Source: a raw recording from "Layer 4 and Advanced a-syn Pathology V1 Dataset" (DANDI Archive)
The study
Alpha-synuclein preformed fibrils, which seed Lewy-like aggregates, were injected into mouse primary visual cortex (V1), and neuronal calcium was imaged there in vivo: in layer 4 at 3-6 months after injection, and in other mice at a later stage of pathology.

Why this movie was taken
It is one of many recordings collected to follow V1 activity; nobody chose it for what it shows. Live Scnn1a-Cre:GCaMP8s mouse 1965, 5 months after injection; the file does not say whether it got fibrils or was a control. The run is labelled DG, read as drifting gratings; stimulus times are not stored. Two-photon imaging of GCaMP8s, mainly in layer 4 excitatory neurons, brighter when they fire; it does not label aggregates. Left: fluorescence, fixed contrast. Right: rise above baseline (dF/F against each pixel's 30th percentile in this clip), black 0% to white +92%; fine speckle is noise, embossed edges are tissue motion. 150 frames, 0-59.6 s, each averaging 4 raw frames (10 per s), so about 0.4 s apart; excerpt of raw frames 196-795 of 1500. Frames rigidly aligned (up to 2 px) and smoothed; bleaching not corrected. Spatial scale not recorded; the picture may be rotated or mirrored.

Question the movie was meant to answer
Which cells in this field change in calcium signal during the visual stimulation run, when, and how alike in timing are they?

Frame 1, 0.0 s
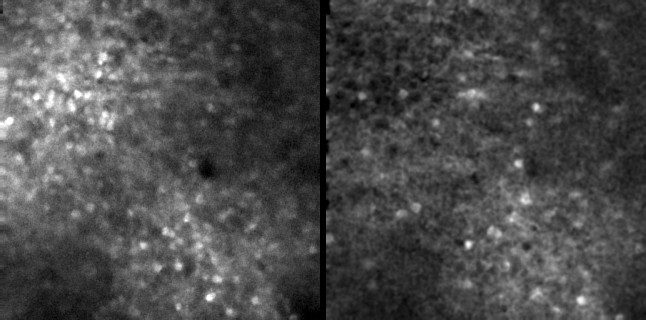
Layer 4 excitatory neurons of primary visual cortex receive thalamic input from the eyes and pass it on, mainly to layer 2/3. When one fires, calcium enters through voltage-gated channels and binds GCaMP8s, which brightens within tens of milliseconds and fades over a longer period, so each 0.4 s frame reports recent spiking, not single spikes. In mouse V1 generally, neurons prefer particular grating orientations, and neighbours often differ, so drifting gratings should recruit scattered subsets in turn. The wider study asks whether seeded alpha-synuclein aggregation disturbs this activity; this animal's treatment is unknown, so nothing here can be assigned to pathology.

At the start individual cells are sparsely active over a field that is raised as a whole. Roughly a dozen or two scattered somata stand above their surroundings, several of them below the round unlabelled gap that is probably a blood vessel, while most cells do not stand out. The neuropil, the mesh of dendrites and axons, is above baseline everywhere, but most among the cells below the vessel, where the regional signal is nearly 40% above its low level, suggesting shared input that is stronger there. The brightest cluster in raw fluorescence, at the opposite side, rises less, by about 17%, so its brightness probably reflects indicator expression, optical access or steady activity. Whether a grating is on now cannot be told.

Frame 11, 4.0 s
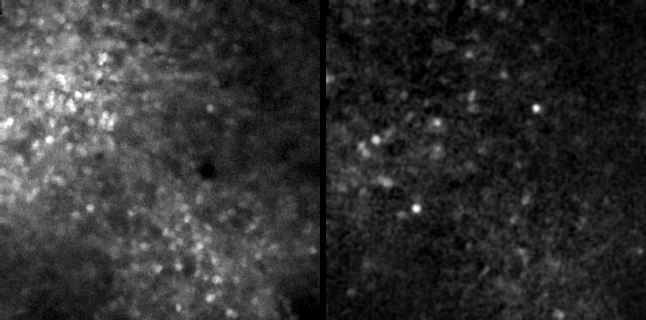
Activity has passed from one small set of layer 4 neurons to another, with different time courses. The cells just below the vessel and their surrounding neuropil start to fall within the first second, although one soma there holds its calcium until about 3.2 s. By 2.0 s, two adjacent neurons at the edge of the brightly expressing cluster and an isolated cell farther off have risen within about the same 0.8 s. One of the pair becomes the strongest of the group at 2.8-3.2 s and is clearly fading by 4.0 s, while the isolated cell stays high. Another neuron, on the far side of the vessel, is raised throughout, so it probably keeps firing.

The near-simultaneous onset suggests shared drive, perhaps a grating suiting these cells, but spontaneous activity or a change in arousal would also fit. The neuropil rises weakly again around 2.8-3.2 s, then drops across the field by 4.0 s, as if common input had waned, though a small focus shift could contribute.

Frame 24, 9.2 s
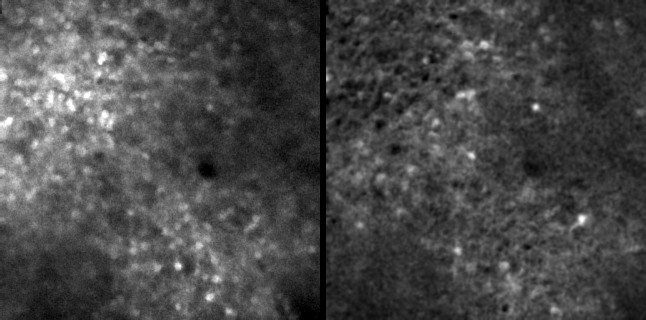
The layer 4 neurons that were active together at 4.0 s wind down at similar rates, and others take over. The isolated cell and its partner at the edge of the brightly expressing cluster lose about half their calcium signal by 4.8-5.6 s, then linger at a low level until about 7.6 s before reaching baseline, consistent with spiking that first slows and then stops. A small neighbouring group nearer the vessel strengthens around 5.6 s and stays raised, unevenly, to 9.2 s. A neuron on the vessel's other side is faintly raised at 7.6 s and clearly bright at 9.2 s, with a short extension that may be a dendrite or a neighbouring cell. The persistently active neuron declines only late, so firing is probably being renewed there.

The whole field loses about a sixth of its signal between 5.2 and 6.4 s, including areas with few visible somata, and regains it by 7.6 s. The loss is similar in every region, so neuropil input shared across the field, visual or arousal-linked, is a likely cause; a small focus shift is not excluded. Embossing at 9.2 s shows slight sideways tissue motion, which can mark cell edges but cannot change the average signal of whole regions.

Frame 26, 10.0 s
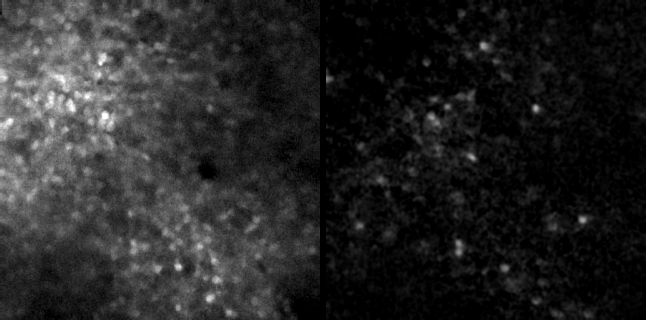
The shared rise across the field collapses within 0.8 s, while a sparse set of layer 4 neurons keeps its calcium. Neuropil is already falling at 9.6 s and lies near baseline by 10.0 s, but several scattered somata still stand out, so their spiking is probably recent or continuing rather than a reflection of the background. The neuron across the vessel dims in step with the field but still stands well above its own surroundings. Its extension is faint at 9.6 s and gone at 10.0 s, so calcium there may have been brief, or displacement may have exposed it only for a moment.

A few neurons gain instead: one soma in the lower cell group is joined by an immediate neighbour at 9.6 s, and a small knot at the edge of the brightly expressing cluster becomes distinct by 10.0 s, against the general fall. Shared local input could explain this.

The fall takes 16-25% from every region, more than a small sideways movement could produce, so the embossing at 9.2 s and the field-wide rise are better read as separate things. A drop in shared visual or arousal-linked drive to the neuropil would fit.

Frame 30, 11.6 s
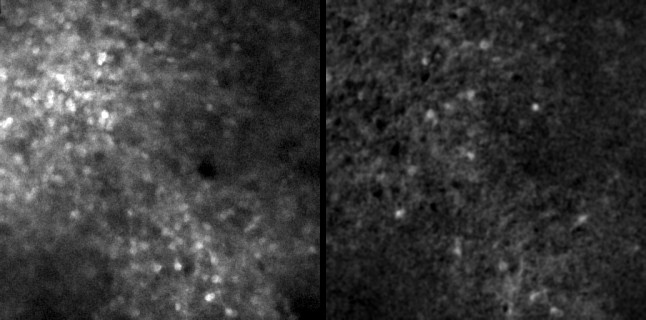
The layer 4 population goes through a trough and then an abrupt field-wide rise, while a few neurons keep their own timing. Between 10.0 and 10.8 s neuropil and most somata sink to or below baseline. The knot beside the brightly expressing cluster, a soma between it and the vessel, and an isolated neuron beyond the vessel dim but remain detectable throughout, so they are probably still spiking. The lower pair and the neuron across the vessel fade more fully, as expected when calcium clears without renewed firing.

By 11.6 s every region has risen by 15-19% within one frame, poorly labelled areas included. Input reaching the whole network at once, from a grating or from arousal, would fit; the trough at 10.8 s comes about 4 s after the one near 6.4 s. Sharp dark edges beside somata mark a slight sideways movement in the same frame, which cannot lift whole regions but could make the neuron's extension reappear. One soma below the expressing cluster, inconspicuous at 11.2 s, now clearly exceeds its surroundings. It may have just fired, but its coincidence with the movement means only persistence would make that convincing.

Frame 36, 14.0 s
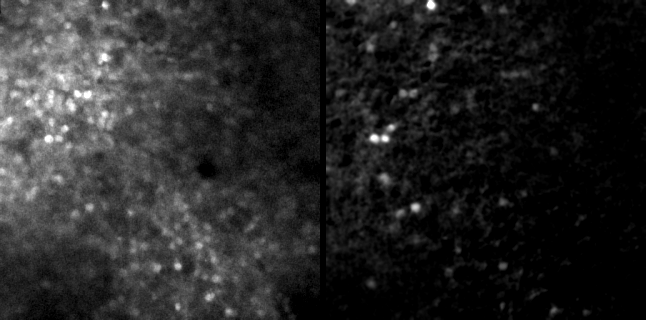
A new group of layer 4 neurons fires nearly together, mostly within and around the brightly expressing cluster, giving the clearest sign so far of shared drive. A soma at the field's edge is already strong at 12.4 s. Two touching neurons in the cluster appear faintly then and are among the strongest by 12.8 s, joined by a third neighbour. Several others, including a cell beside the soma flagged at 11.6 s, peak around 13.2 s. Meanwhile the neuron across the vessel peaks at 12.0-12.4 s and fades, so activity passes between subsets.

A new grating favouring these cells could explain this, as could a spontaneous or arousal-linked burst. Neuropil rises with their onset but falls to baseline by 14.0 s, while the pair stays bright and the others dim unevenly. That makes tissue motion an unlikely source of the somatic signals and suggests firing is ending at different times. The soma flagged at 11.6 s persists beyond 13 s, supporting real spiking.

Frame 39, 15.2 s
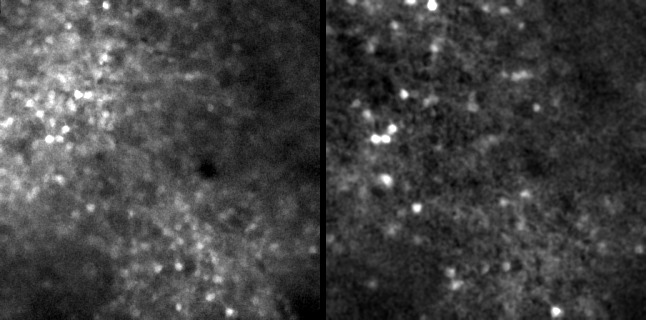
The layer 4 network goes from a quiet spell into a renewed rise in activity, with new neurons joining cells that were still active. Neuropil stays in its trough through 14.4 s, then the field rises in two steps, at 14.8 and 15.2 s. The touching pair in the expressing cluster and the soma at the field's edge stay bright throughout, so they are probably still firing. The pair's third neighbour, raised since about 13.6 s, also holds through the trough and begins to climb further. A soma below the cluster and one at the far lower edge are up at 14.8 s. Below the vessel, one neuron lights up at 15.2 s beside another that was already raised. Not every cell follows: of two neighbours below the cluster, one stays bright while the other fades into the background.

The neuropil gains about 30% around and below the vessel but only about 11% in the expressing cluster, an unevenness that favours real input over a uniform change in brightness. This is also the third cycle in a row: troughs near 6.4, 10.8 and 14.4 s are about 4 s apart. Other recordings of this run type, in this mouse and in others, carry a 4 s rhythm at the same phase of the run, which points to the visual stimulus sequence as the probable pacemaker. Cells with different tuning or thresholds would then join at different times.

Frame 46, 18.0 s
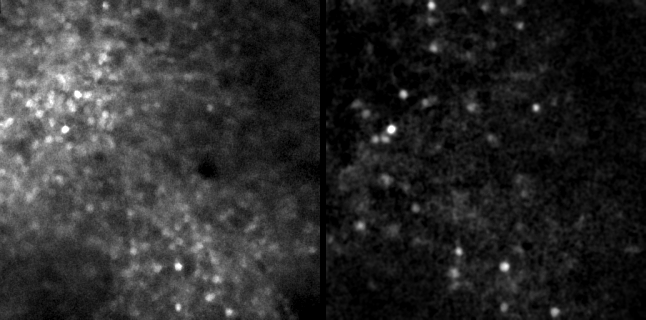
The group of layer 4 neurons recruited around 13-15 s now disengages at different rates, while a few others, mainly toward the lower cell group, take over. The touching pair dims stepwise from 15.6 to 18.0 s, but their third neighbour climbs over the same seconds and is at its strongest by 18.0 s, so adjacent cells are not simply sharing one local signal. The somata below the expressing cluster fade over about two seconds. GCaMP8s usually clears faster after brief spiking, so firing is probably tapering rather than stopping at once; adaptation or waning input could cause that.

Meanwhile one neuron in the lower group strengthens from about 16 s to 18.0 s. A second, nearer the vessel, emerges around 17 s, and another below the cluster appears at 17.2 s and persists. These spread onsets give little sign of one synchronising event.

Neuropil drops by 7-9% in every region within one frame, between 15.6 and 16.0 s, and most active somata outlast it. A brief fall in shared input would fit, and GCaMP8s is fast enough to follow it at this frame rate.

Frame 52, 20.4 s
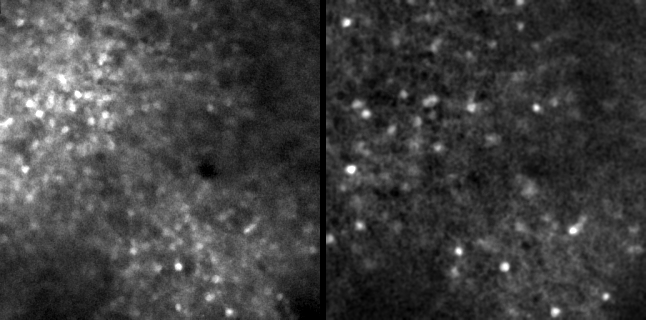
The layer 4 network keeps handing activity from neuron to neuron rather than firing as one group. The last strong member of the earlier trio stays high until 19.6 s, then falls to about half its peak by 20.4 s, as expected when sustained firing gives way. A neighbour in the expressing cluster rises by 18.8 s, and a soma below it emerges around 18.4-18.8 s and strengthens through 20.4 s. A cell at the far upper corner turns on abruptly only at 20.0 s. These spread onsets argue against one shared trigger. Several neurons stay high throughout, notably in the lower group.

Neuropil rises at 18.4-18.8 s, drops by 19.2 s and rises again from 20.0 s. The emerging soma gains through the trough, so its signal is probably genuine spiking.

Across the vessel a different cell now leads. The neuron that was bright at 9-13 s shows only weak calcium, while the body adjoining it, where the short extension lay, rises from about 18.4 s, gains steadily through the neuropil trough and dominates at 20.0-20.4 s. Two neighbouring cells, or a soma and a thick process, would explain this exchange.

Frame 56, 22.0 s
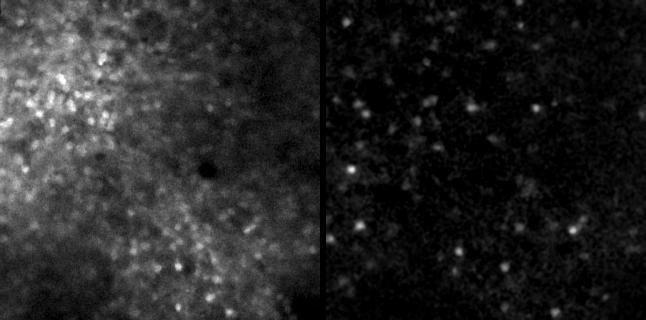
The layer 4 population winds down with little new recruitment, so this looks like shared activity waning more than a handover. Neuropil declines gradually from 20.4 to 21.6 s, then drops by a further 6-11% in every region by 22.0 s. The upper-corner cell, which turned on at 20.0 s, has lost about a third of its peak by 21.2 s but then holds level, as if an initial burst were followed by continued, slower firing. Several lower-group somata fade more slowly, so their firing is probably tapering. A strong soma below the expressing cluster holds on longer, and another farther down strengthens slightly as the field falls, which suggests continued or renewed spiking. One faint neuron below the vessel becomes distinct at 20.8-21.2 s, then weakens.

Across the vessel, the cell that now leads peaks at 20.8-21.2 s and then eases, while its weaker neighbour also remains visible at 22.0 s. Their separate shapes and histories support two adjoining active structures rather than one cell slipping in and out of focus.

The cell pattern lies in almost the same place at 22.0 s, so sideways movement does not account for the final drop. A grating ending or falling arousal remain possible.

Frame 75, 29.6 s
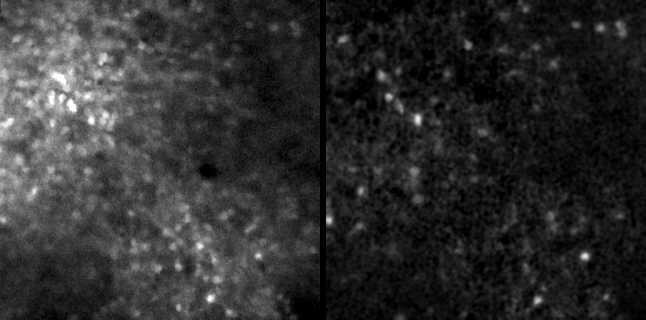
The layer 4 population replaces most of its active set over these seven seconds, so the decline seen at 22.0 s was a pause rather than a lasting wind-down. By 23.2 s neuropil has risen again, and the strong soma below the expressing cluster stays high until about 25.6 s before fading. The leading cell across the vessel and its weaker neighbour fade gradually and are barely visible by 27.2 s, fitting waning spiking and calcium clearance.

At 24.4 s an upper-corner cell and one at the field's far edge step up together. Meanwhile a row of neighbouring somata in the expressing cluster builds up. Its brightest member has risen by 23.2 s, the others are distinct by 25.6 s, all remain faintly visible in the deep field-wide trough at 26.0-27.2 s, and the row steps up again at 27.6-28.4 s as the field recovers by about a fifth in one frame. A second upper-corner cell joins at 28.0 s. Persistence through the trough favours real firing in the row, and the joint steps so far apart suggest input that is not purely local. A new grating or arousal could supply it; the tissue did not shift sideways at 27.2 s.

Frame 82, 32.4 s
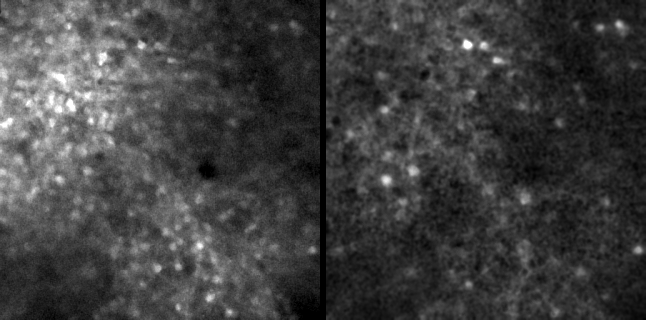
The layer 4 population hands over again: the row in the expressing cluster winds down while a separate trio is recruited in sequence. The row stays visible through the field-wide trough at 30.0-30.4 s but keeps dimming as the field recovers by 31.2 s. Its decline therefore runs against the background and probably reflects waning spiking with calcium clearance. Two bright lower-group somata fade over the same period.

Beyond the cluster, a soma already modestly raised at 29.6 s strengthens by 31.2 s. Its neighbour joins at 31.6 s, and a third cell emerges at 32.0 s and is strong by 32.4 s. This stepwise onset suggests shared drive reaching cells with different tuning or thresholds, perhaps a new grating or local connections. Below the cluster, one soma rises from 31.6 s as the cell next to it fades, so neighbours again differ.

Another soma brightens inside the cluster at 32.4 s, but the raw cell pattern there also shifts, so movement could explain it. The upper-corner cells stay active throughout.

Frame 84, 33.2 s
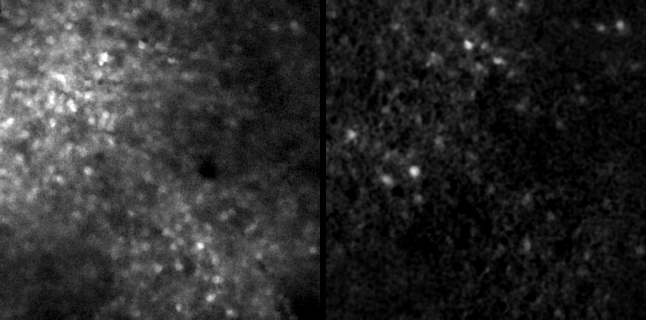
The layer 4 population falls back toward a field-wide trough, and the few neurons that stay raised follow separate time courses. Neuropil drops in two steps, at 32.8 and 33.2 s. Somata just below the vessel, in the lower group and at the field's far edge fade almost into the background with it, as expected if their spiking stopped or shared input waned.

Below the expressing cluster, two neighbouring somata exchange dominance: one eases slightly while the other climbs against the falling background by 32.8 s and stays bright. A cell at the cluster's outer edge rises by 32.8 s and, relative to its surroundings, holds its level at 33.2 s, so it is probably still firing. These differences favour cell-specific spiking over movement.

The sequentially recruited trio splits. Its middle member loses about a third of its signal relative to its surroundings, so its firing is probably tapering, while the outer two mostly dim with the field and still stand well above it. The upper-corner cells persist. A knot inside the cluster emerges at 33.2 s, but the raw cell pattern shifts slightly there, so movement may contribute to it.

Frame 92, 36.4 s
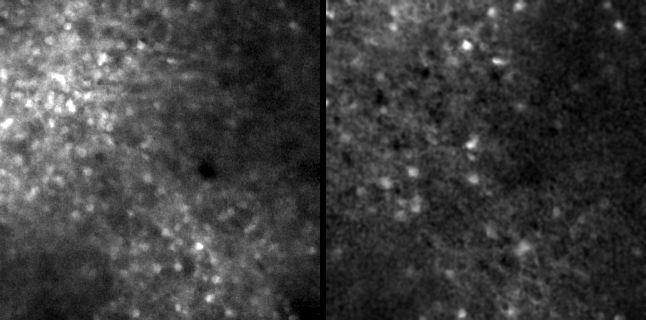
The layer 4 population reaches its deepest trough of this stretch at 34.0 s, recovers part way, dips again at 34.8 s and then rebounds with a partly new active set. Between the expressing cluster and the vessel, three neighbouring somata are recruited in sequence: the lowest appears faintly at 34.4 s, the middle one by 34.8 s, and the uppermost emerges at 35.2-35.6 s and is strongest by 36.0-36.4 s. The first two keep gaining through the second dip, which favours real spiking, probably from shared drive reaching cells at different thresholds.

The two somata below the cluster nearly fade by 34.8 s, then recover only partly, so their firing probably paused and resumed. The outer members of the earlier trio dip around 34.4-35.2 s and strengthen again; the middle one stays weak. One upper-corner cell persists while its neighbour fades out between about 34.4 and 36 s.

The rebound adds 9-14% in every region within one frame at 35.2 s, close to 4 s after the similar rise at 31.2 s, so a new step of the visual sequence is a likely source. The knot inside the cluster behaves oppositely, standing out in the trough and fading to a dark spot as neuropil rises; slight sideways movement probably explains that knot, but not the field-wide rebound.

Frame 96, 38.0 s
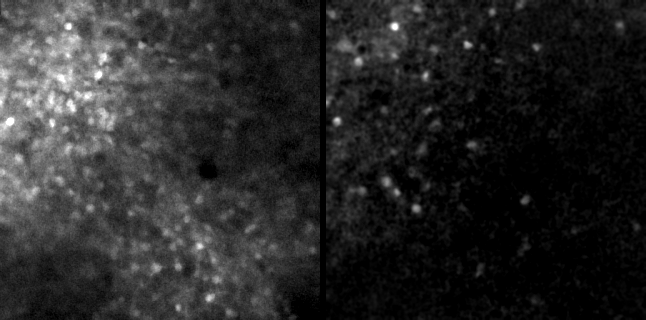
Scattered layer 4 neurons start firing together as the wider field falls quiet. A soma below the expressing cluster surges by 36.8 s while neuropil is still high. By 37.2 s three widely separated cells have risen within about one frame: one at the upper edge, one well beyond the cluster and one just below the vessel. They come up as neuropil drops, so cell-specific spiking from a shared drive, perhaps a new grating, is more likely than a brightening background, although a chance coincidence is possible. Their durations differ: the cell below the vessel is already dimming at 37.6 s, while the upper-edge cell stays strong at 38.0 s.

The sequence between the cluster and vessel ends unevenly: its middle and lowest somata drop out by 36.8 s, while the uppermost, recruited last, dims more gradually.

The neuropil's fall by 38.0 s is uneven. It loses 12-15% in the lower half of the field but only about 4% in the expressing cluster, as if different patches of cortex were losing input at different times; a uniform brightness change would not do this. Several somata in and beside the cluster become distinct, so cells there are probably joining while the rest quiets, although slight displacement of the raw cell pattern leaves the faintest of them uncertain.

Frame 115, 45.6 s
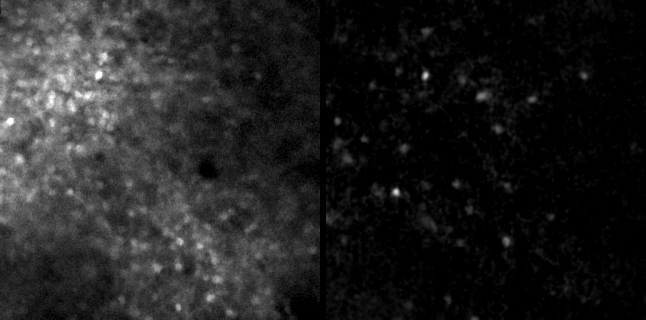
The layer 4 population enters a long quiet spell, then begins a weak, dispersed recovery. The coincident cells at 38.0 s have faded by 39.2 s while neuropil rises again; by 40.4 s the whole field is at or below baseline and stays mostly there to 44.0 s, with only weak lifts at 41.2 and 43.2 s. Earlier troughs lasted about one to two seconds, so this is longer than the usual lull between rises. Falling arousal, or a visual stimulus that suits few of these cells, could explain it; bleaching may deepen it, and a small focus drift is not excluded, although the cell pattern in the expressing cluster stays sharp.

Two somata, one in the cluster and one below it, stay bright throughout. The lower one, which switched on at about 38.4 s, strengthens again around 44.0 s as the other dims, so both are probably still firing under separate drives. A lower-group neuron, bright with short extensions at 39.2-39.6 s, decays over several seconds, too slowly for one brief burst.

Neuropil recovers patchily, first on the side far from the cluster. By 45.6 s several scattered somata rise modestly, including one beyond the cluster and one in the lower group, suggesting gradual re-engagement rather than a single synchronising event.

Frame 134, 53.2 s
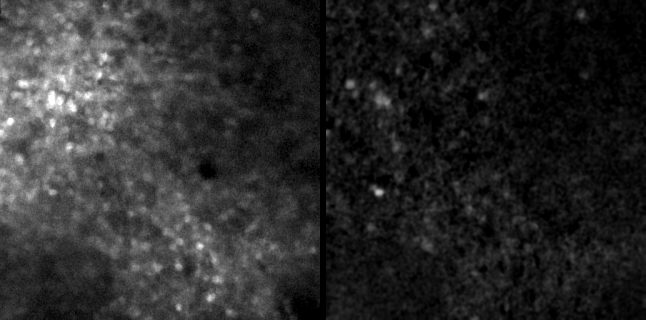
The weak recovery at 45.6 s turns out to be brief and confined to a few layer 4 neurons: a sparse set peaks around 46.8-49.6 s while neuropil stays low, then almost the whole field falls below baseline by 52.0 s.

Two neighbouring somata below the expressing cluster show the clearest handover. The one active since the quiet spell starts to fall after 50.0 s and tails off to about a third of its peak by 52.0 s, where the field-wide trough almost hides it. Its partner, weak at 46.8 s, leads by 50.8 s, nearly doubles its fluorescence relative to its surroundings at 51.6 s while the field is sinking, and is still bright at 53.2 s. Opposite changes so close together argue for cell-specific firing, perhaps different tuning or local competition, over a shared focus shift. A soma between this pair and the vessel peaks near 48.0 s and fades over several seconds, so its firing probably tapers.

By 53.2 s neuropil has risen diffusely, a knot in the cluster seen at 49.6 s strengthens again and an upper-corner cell stands out. Renewed input or arousal could explain this, but the softer raw cell pattern leaves movement possible for the knot.

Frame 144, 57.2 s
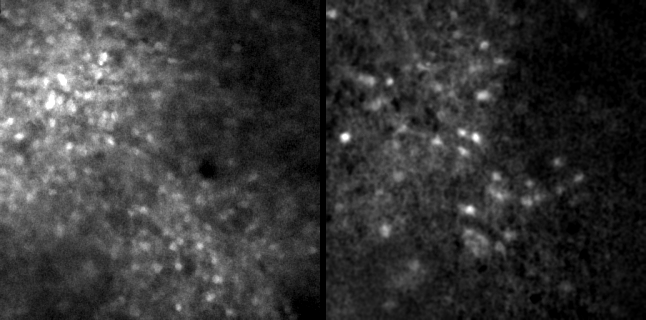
The layer 4 population falls almost silent, then re-engages through the broadest staggered recruitment for some time. At 54.0-54.4 s neuropil is below baseline nearly everywhere. The knot in the expressing cluster, a cell beyond it and the handover partner below still stand out, so they are probably still spiking; uncorrected bleaching could deepen so late a trough. The field then jumps by 20-31% in every region at 54.8 s and rises further at 55.2 s. The partner weakens by 55.2 s and fades by 56.0 s, just as others rise, so its activity is not tied to the group's.

Two neighbouring somata between the cluster and vessel appear by 55.2 s, just after this lift. A soma at the cluster's outer edge surges at 55.6 s and stays bright, and a row inside the cluster follows by 56.0 s. A third neighbour joins the pair at 56.4 s, and a cell below the vessel switches on abruptly at 57.2 s. Neuropil eases at 55.6 s while several of these cells keep gaining, then climbs again to 57.2 s, mainly in the labelled half. The sudden field-wide lift followed by cells joining one after another looks like a shared input, perhaps a new grating or arousal, that different neurons answer at different times.

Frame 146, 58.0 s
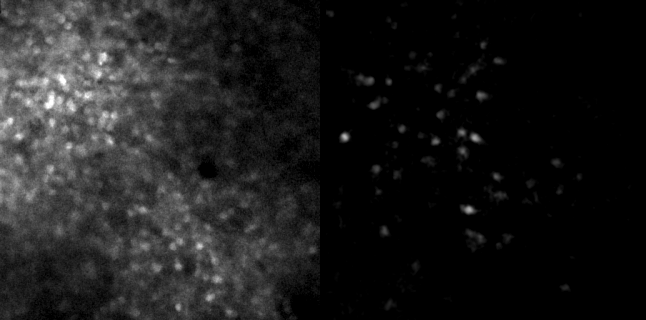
The staggered recruitment keeps going as the background falls away: nearly all the layer 4 neurons that led at 57.2 s still hold calcium at 58.0 s, and a few join late. One soma below the expressing cluster, little above background at 57.2 s, is distinct by 57.6 s and stays so, as does a cell in the far lower part of the field. Two faint somata in and beside the cluster also become better defined. The trio between cluster and vessel, the soma at the cluster's outer edge and the cell below the vessel remain strongest, so they are probably still firing. By contrast, the upper-corner cell and some somata near the vessel fade.

Neuropil eases at 57.6 s, then drops below baseline everywhere, losing 18-27% of its signal in each region since 57.2 s, poorly labelled areas included, while somata stay sharp and in place. A focus shift fits poorly. The drop comes about 4 s after the trough at 54.4 s, in step with the rhythm seen earlier, so waning of a repeating shared input is the likelier reading; a brightness change locked to the same sequence is not excluded.

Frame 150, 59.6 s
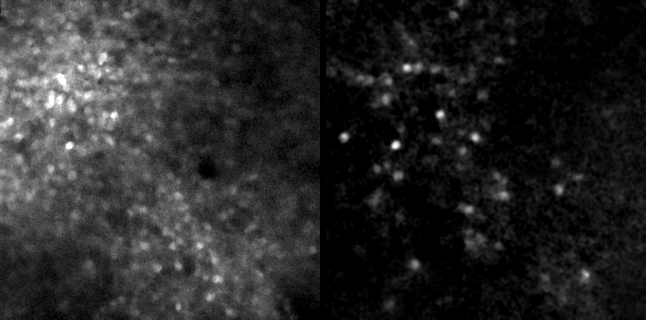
The layer 4 population hands over again, with new neurons firing as part of the previous set winds down. Below the expressing cluster, one soma is faint at 58.4 s, distinct at 58.8 s while neuropil is still below baseline, and the brightest cell by 59.2 s; it holds to 59.6 s, so it is probably firing repeatedly. A cell in the far lower field also strengthens from 58.8 s. A row within the cluster and a neuron across the vessel become strong only at 59.2-59.6 s, so onsets are again spread over about a second. A new grating or arousal could drive this, with cells reaching threshold at different times.

Within the trio between cluster and vessel, one soma stays bright while its two neighbours fade, which again suggests cell-specific firing.

The background returns at 59.2 s by 9-14% in each region, even where labelling is poor. This is close to the 4 s spacing from the lift at 54.8-55.2 s, which favours shared neuropil input over a chance change in brightness; the somata that led it are firmer evidence of spiking.

